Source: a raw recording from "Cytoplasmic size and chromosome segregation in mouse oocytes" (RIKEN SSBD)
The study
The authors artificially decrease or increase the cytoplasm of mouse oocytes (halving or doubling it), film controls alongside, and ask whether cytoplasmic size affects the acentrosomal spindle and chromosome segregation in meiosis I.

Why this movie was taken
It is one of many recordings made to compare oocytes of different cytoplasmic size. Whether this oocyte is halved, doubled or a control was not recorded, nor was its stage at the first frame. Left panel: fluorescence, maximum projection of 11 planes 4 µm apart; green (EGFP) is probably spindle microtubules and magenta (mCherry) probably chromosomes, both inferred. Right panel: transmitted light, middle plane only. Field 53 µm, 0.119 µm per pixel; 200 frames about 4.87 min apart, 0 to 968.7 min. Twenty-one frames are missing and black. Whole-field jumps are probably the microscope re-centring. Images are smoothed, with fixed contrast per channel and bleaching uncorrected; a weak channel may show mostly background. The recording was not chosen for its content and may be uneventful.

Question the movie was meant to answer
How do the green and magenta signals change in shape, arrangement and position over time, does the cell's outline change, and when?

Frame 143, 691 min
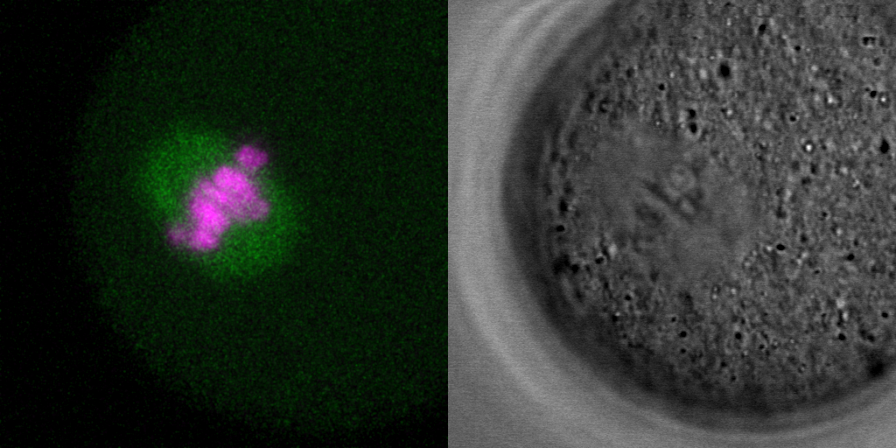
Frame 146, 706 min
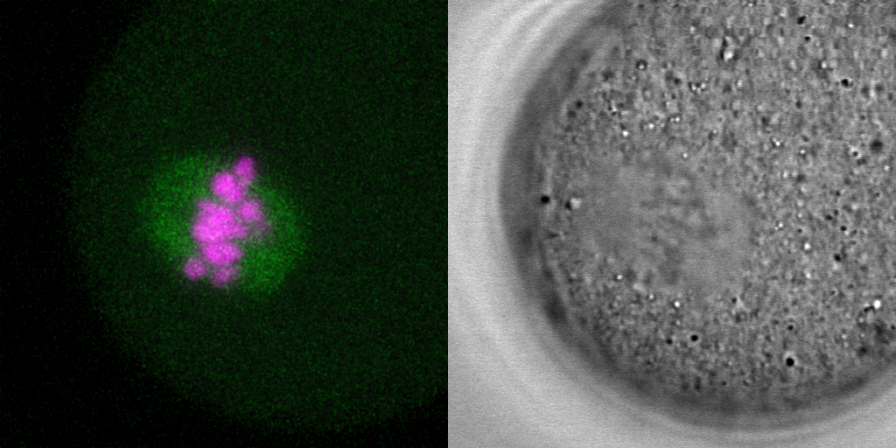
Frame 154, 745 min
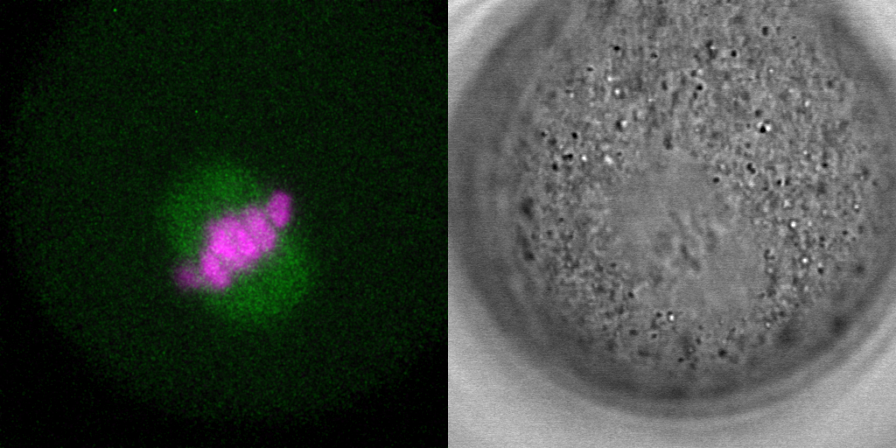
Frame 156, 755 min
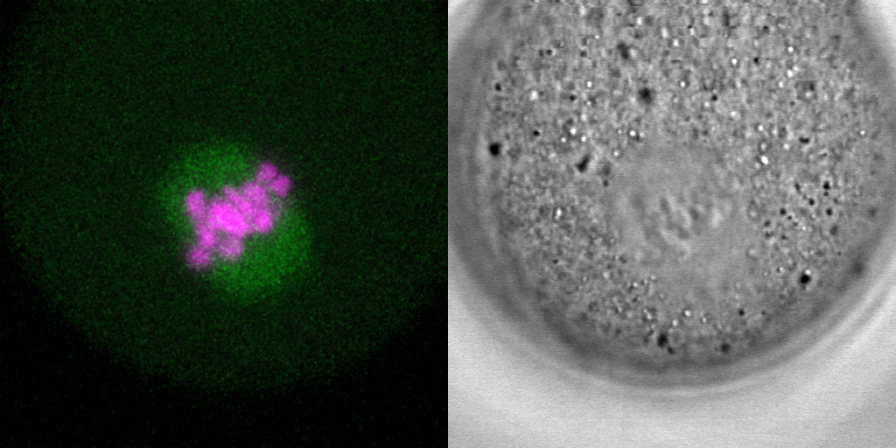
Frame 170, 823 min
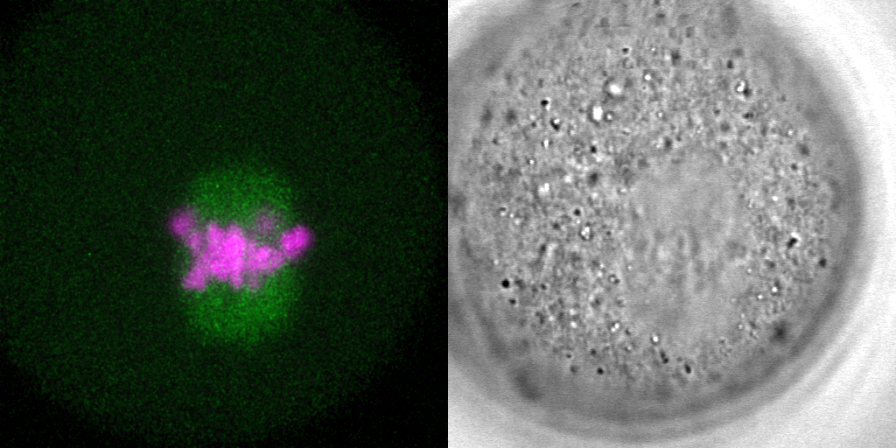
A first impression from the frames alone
Anaphase starts about 14.4 h after nuclear breakdown in a small oocyte whose plate repeatedly sheds bivalents. Seen: nuclear breakdown at about 15-29 min; a plate forms by about 321 min and is shown flat by 385-497 min; homologues first open out at about 886 min. Known: other mouse oocytes divide about 7-9 h after breakdown (PMC6168559), and my notes put two others in this dataset at about 7-8 h. The cell is about 56 µm across, but one of those others was only slightly larger, so size alone is a weak explanation. Inference: a few persistently incorrect attachments could keep a checkpoint that is stronger in a small cytoplasm active for hours. Light stress or weak APC/C activation are alternatives.

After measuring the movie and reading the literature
Late-dividing mouse egg had an unusually short spindle
One small mouse egg cell took about 14 hours to separate its chromosomes, against 7 and 8 hours in two others; its chromosome plate was no more disordered than theirs, but its spindle was shorter, and whether that caused the delay is untested.

What cannot be settled comes first. Testing whether the checkpoint caused this delay needs kinetochore, Mad2 or cyclin B markers, Mps1 inhibition and more cells. None is available, so the cause is untested.

The delay is real in this one cell. Its nucleus breaks down at 19-29 min and its homologues part at 886 min, about 14.4 h later. The two other single-nucleus recordings take 7.0 and 8.2 h, within or at the edge of the published 7-9 h. A large oocyte with two nuclei, L31, is undivided at least 12.4 h after breakdown.

The plate does not explain it. The spindle turns, and an obliquely viewed plate looks scattered; the broadest episodes come when the spindle looks round. Side-on, the plate is 8.05 µm thick against 7.29 µm in L29, not distinguishable on a nominal test. L4 divided on time with a plate of 9.9-11.5 µm. A mild broadening at 12-14 h is real, but flat plates at 5 h and 8 h were not followed by division.

Size alone is weak too: 56.9 µm against about 60.5 µm in L29.

The spindle does differ. At 4-7 h it is 18.4 µm long, against 23.1, 25.8 and 27.6 µm in the other three movies. The images are maximum projections, so tilt could shorten it. I therefore compared only edge-on plates: 18.9 µm (18.4-20.3) against 23.3 µm (22.2-24.2) in L29. A tilted L29-shaped spindle would have shown a visibly thicker plate. Projection does not account for the difference, although marker level might: green contrast is lowest in this cell.

Several measurements go against spindle length as the cause. L31 is late with the longest spindle, so a short spindle occurs in 1 of 2 late cells and 0 of 2 on-time cells. This spindle was well elongated in proportion at 1-2 h (9 of 11 frames at aspect ratio 1.4 or more), rounded up, and touched 1.41-1.45 near 8 h, six hours before anaphase. L4 was round at 3-4 h and still divided on time.

I give about 35% to a short spindle slowing biorientation, 30% to slow APC/C or poor health, and 25% to marker or handling stress. The nearest paper opened is on KIF11-insufficient oocytes, where spindles fail to elongate and anaphase is severely delayed or blocked. What is left as new is one oocyte with no recorded genetic change showing the same pairing. The source abstract says small cytoplasm improves biorientation; the paper itself was not readable, and a review says it measured duration of meiosis I, so this cell may already be a point in a plot.

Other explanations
1. Slow APC/C or generally poor oocyte health, with spindle shape a second symptom (about 30%). For: flat plates at 5 h and 8 h were not followed by division, and plate disorder is not greater than in on-time cells. Against: no APC/C measure exists here; separation once begun looks prompt, without obvious laggards in frames 183-187.
2. Marker or microtubule amount, or stress from injection, manipulation or light (about 25%). For: green spindle-to-cytoplasm contrast is lowest here, 5.7 against 6.8-8.2 (only roughly comparable, since display offsets differ); laser dose and handling are unrecorded. Against: L4 and L29 were imaged with the same planes and interval and divided on time, although their dose is unknown.
3. Small cytoplasm alone strengthening the checkpoint (about 8%). For: reduced volume lengthens breakdown-to-APC/C activation in print. Against: L29, about 6% larger in diameter, divides at 8.2 h; the source abstract expects better biorientation when small.
4. Splice or time-base error (about 2%). Black gaps are only one or two frames long.

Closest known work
PMC12457643 (opened), nearest: KIF11-insufficient mouse oocytes. Same: poor spindle elongation and severe delay or block of anaphase, with EGFP-MAP4 and H2B-mCherry. Differs: genetic depletion, 3D measurement, kinetochores scored. Left as new: only that one dataset oocyte with no recorded genetic change shows the combination.
PMC3220673 (opened): in half-volume mouse oocytes one bivalent keeps the checkpoint active for hours. Differs: spindle shape was not described in the passages read.
PMC10889803 (opened): review citing Kyogoku and Kitajima 2017 and Lane and Jones 2017; reduced cytoplasm prolongs breakdown-to-APC/C activation. The originals were not opened.
PMC6168559 (opened): anaphase and polar body extrusion at 7-9 h after breakdown, confirming the comparison value.
PMC5665484 (abstract only): DNA damage causes a checkpoint arrest without measurable loss of k-fibres or tension; a possible stress route.

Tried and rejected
Plate shedding as the distinguishing feature: rejected; L29 is not different on a nominal test, and on-time L4 has a thicker plate. Size alone: unlikely. Tilt as the cause of the short spindle: rejected by edge-on frames and the geometric bound. Threshold choice: rejected for main, L29 and L4. My own first wording, that aspect ratio reached 1.4 only after 10 h: withdrawn; it did so at 1-2 h and briefly at 8 h. Diameters of L4 and L31: no reliable fit, not claimed. Post-division fate: the movie ends about 83 min after anaphase onset, too early to judge.

